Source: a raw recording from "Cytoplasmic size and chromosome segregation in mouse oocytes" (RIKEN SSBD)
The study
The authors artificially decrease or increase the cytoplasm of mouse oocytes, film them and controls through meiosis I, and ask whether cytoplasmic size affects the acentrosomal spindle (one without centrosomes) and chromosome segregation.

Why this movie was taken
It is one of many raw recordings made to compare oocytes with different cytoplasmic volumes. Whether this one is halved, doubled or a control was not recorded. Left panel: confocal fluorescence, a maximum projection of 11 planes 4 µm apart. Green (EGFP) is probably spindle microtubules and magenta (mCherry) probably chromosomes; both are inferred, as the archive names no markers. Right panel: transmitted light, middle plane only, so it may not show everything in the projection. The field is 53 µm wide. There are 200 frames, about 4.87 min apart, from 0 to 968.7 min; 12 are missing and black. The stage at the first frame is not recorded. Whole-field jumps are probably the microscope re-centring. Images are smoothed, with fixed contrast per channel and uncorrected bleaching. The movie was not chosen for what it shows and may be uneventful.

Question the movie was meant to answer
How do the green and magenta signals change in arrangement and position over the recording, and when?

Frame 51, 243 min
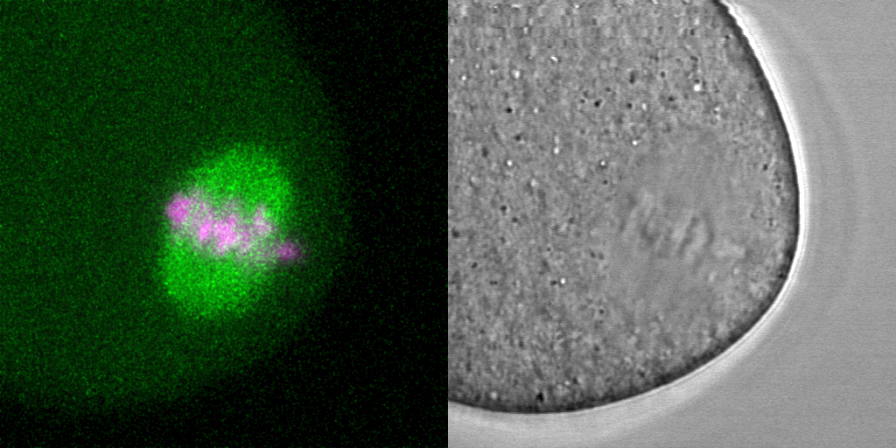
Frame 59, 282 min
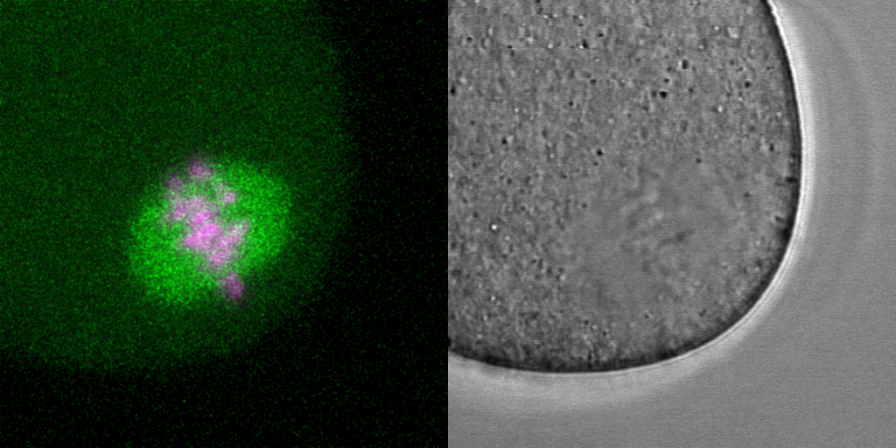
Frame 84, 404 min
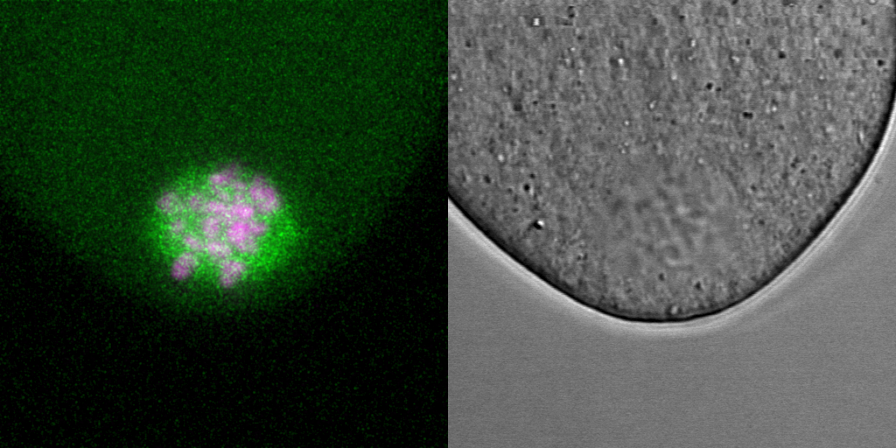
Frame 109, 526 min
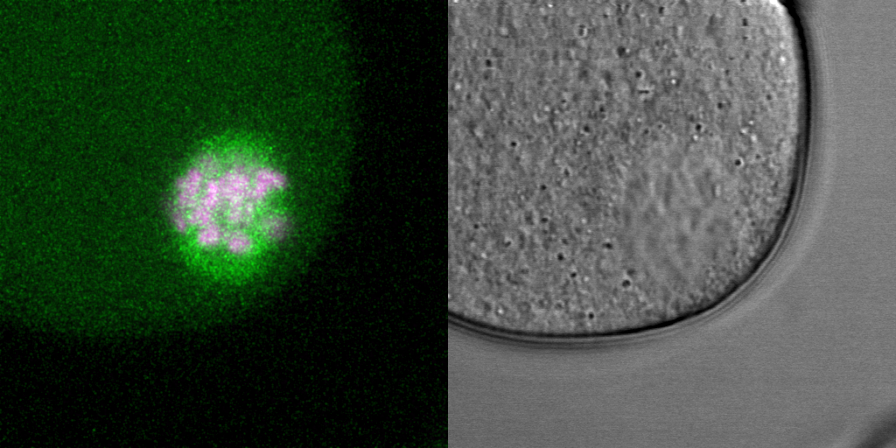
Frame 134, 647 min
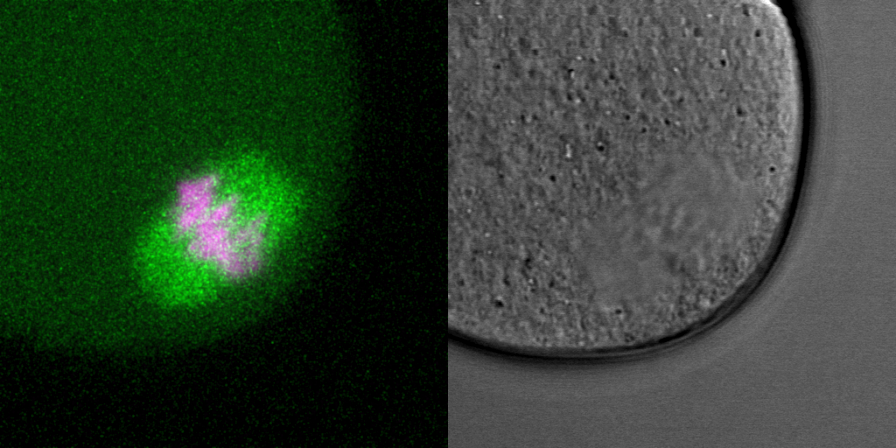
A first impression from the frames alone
Many unsettled chromosomes lie sideways, outside the dense microtubules, rather than near the poles. Seen: single bodies with little overlapping microtubule signal stand off the plate edge at 243, 282, 302 (one at each end), 385, 497 and 910 min. They are displaced mainly across the spindle, close to its equator. Inference: this is not classic failure to congress along the axis. The belt of bivalents may be wider than the spindle can hold, or edge bivalents may have sparse or lateral attachments after incomplete inward movement from the prometaphase shell. That geometry could scale with spindle width and therefore with cytoplasmic volume. Projection can hide faint microtubules, and bodies may not be the same ones over time.

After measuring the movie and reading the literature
Edge chromosomes sit beside, not along, oocyte spindle
In about a third of the side-on frames of this mouse egg cell, usually one chromosome pair sits just outside the side of the division spindle at its equator, most likely a leftover of the normal ring-like arrangement that comes before the final line-up.

The tests that would settle this claim, 3D positions, kinetochore labels and tracked bivalents, cannot be run on these projections. What follows concerns position only.

A mouse oocyte lines up about 20 chromosome pairs on a spindle without centrosomes. The first reader saw single bodies beside the plate rather than near the poles. Such bodies exist: in the main movie 44 of 121 side-on frames have an equatorial peak outside the spindle's half-maximum outline, and 29 of 121 with a 5% stricter edge. They lie a median 1.1 um along the axis and 6.0 um across it.

The claim needs narrowing. Usually there is one body per frame, at most 15% beyond the outline, with green no higher than on bare flank. Of six cited times two are clear, two marginal, one has no peak outside and one is too tilted. All 52 outside peaks are equatorial, but a formed plate almost forces that. Counting peaks more than 4 um off the equator instead gives 30 of 121 frames, falling to 11 of 83 in the best side-on frames, against 26 of 83 with a lateral body. So lateral bodies outnumber axial ones in this oocyte. In L5 and L10 the reverse holds (23 against 14 of 28; 22 against 14 of 62), and the strict lateral count in L5 is only 2 of 28.

The best explanation is ordinary: remnants of the prometaphase belt. Plate width falls from 1.22 to about 1.0 spindle widths. The nearest paper opened, PMC12457643, describes chromosomes on the equatorial rim and more merotelic attachment in the outer region. Against a simple remnant, outliers rise again at frames 166-196 (15 of 28). Attachment, 'unsettled' state and scaling with cytoplasm are untested. In L27 edge bodies persist until shortly before anaphase, so they need not block it.

Could projection have produced this? In part: tilt moves rim chromosomes and blurs the edge, and the count depends on the outline. Overlying spindle cannot create low green in a maximum projection, and separate bodies are visible.

One further pattern appeared. In four of four oocytes the metaphase plate sits about half a micrometre or less, up to 0.83 um, towards the cell interior relative to the microtubules. It reverses with the cell's orientation, survives five thresholds, and is absent in early central spindles of two oocytes; synthetic symmetric spindles give 0.02-0.09 um. But L5 shows it early and far from the edge, L10 is weak at first, and edge distance does not predict it consistently. Refraction is not excluded, and I had no searches left for it. The stacks with bead-calibrated channels would decide.

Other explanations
1. Axial congression failure: about 10% for the edge bodies themselves; it coexists elsewhere in the plate. For: peaks >4 um off the equator in 30/121 main frames, and in more frames than lateral outliers in L5 and L10. Against: only 4/121 main frames exceed 5.5 um, and 11/83 axial against 26/83 lateral in the best side-on frames.
2. Projection or mask effect: about 20% as the main cause. For: the bodies exceed the outline by at most 15%, and the count falls from 44 to 29 of 121 with a 5% stricter edge. Against: overlying spindle cannot lower green in a maximum projection, and separate bodies are visible.
3. Belt too wide, scaling with cytoplasm: about 10%, untestable here. Fitted diameters about 55 um (main, L27), 59 (L10), 72 (L5), from partial arcs; the largest has the fewest strict outliers (2/28), but treatments are unknown and n=4.
4. Sparse, lateral or merotelic attachment at the edge: about 30%, compatible with the best explanation, untested. Outer-region bias of merotelic attachment is in PMC12457643.
5. Plate off-centre towards the cell interior: possible contributor; it does not explain cortex-facing bodies in frames 45-56.

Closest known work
Nearest: PMC12457643 (opened; same senior author as the source). Same: it describes the prometaphase belt on the equatorial rim (citing Kitajima 2011), and a distinct outer region (>=5 um from the equator centre) where merotelic attachments are favoured even in controls and pairs fail to stretch when Kif11 is reduced. Differs: kinetochore-based; the passages read do not count bodies outside the microtubule outline. Left as new: only that count, and the plate offset.
PMC11423871 (opened in part): forces perpendicular to the axis and chromosome repulsion, in mouse MII.
PMC7125192 (opened in part): misaligned chromosomes before anaphase I in 15-21% of control oocytes, scored as away from the plate or by plate bounding-box width.
PMC6063951 (opened in part): more tubulin in the cortical spindle half in MI; an asymmetry relative to the cortex, but between halves along the axis.
PMC7253481 (opened in part): same type of markers; its Fig. 1 marks chromosomes that fell off the spindle.
PMC12800424 (opened in part): cytoplasm size in embryos; cites the source.
Kitajima 2011 and Takenouchi 2024 are known only as cited.

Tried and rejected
First mask (0.4 threshold, convex hull) missed visible edge bodies; replaced.
'All 52 outliers are equatorial' as proof against axial misalignment: withdrawn, because it is partly forced by the plate; replaced by counts of peaks off the equator.
Within-window fits of lab shift against inward offset were ill-conditioned; replaced by a fit across movies.
A relation to cytoplasmic size: not testable with four oocytes of unknown treatment.
A consistent cortex-facing side for the outliers: rejected.
A consistent dependence of plate offset on edge distance: not found.
Quantitative tracking of individual bivalents: not attempted, projection too crowded.

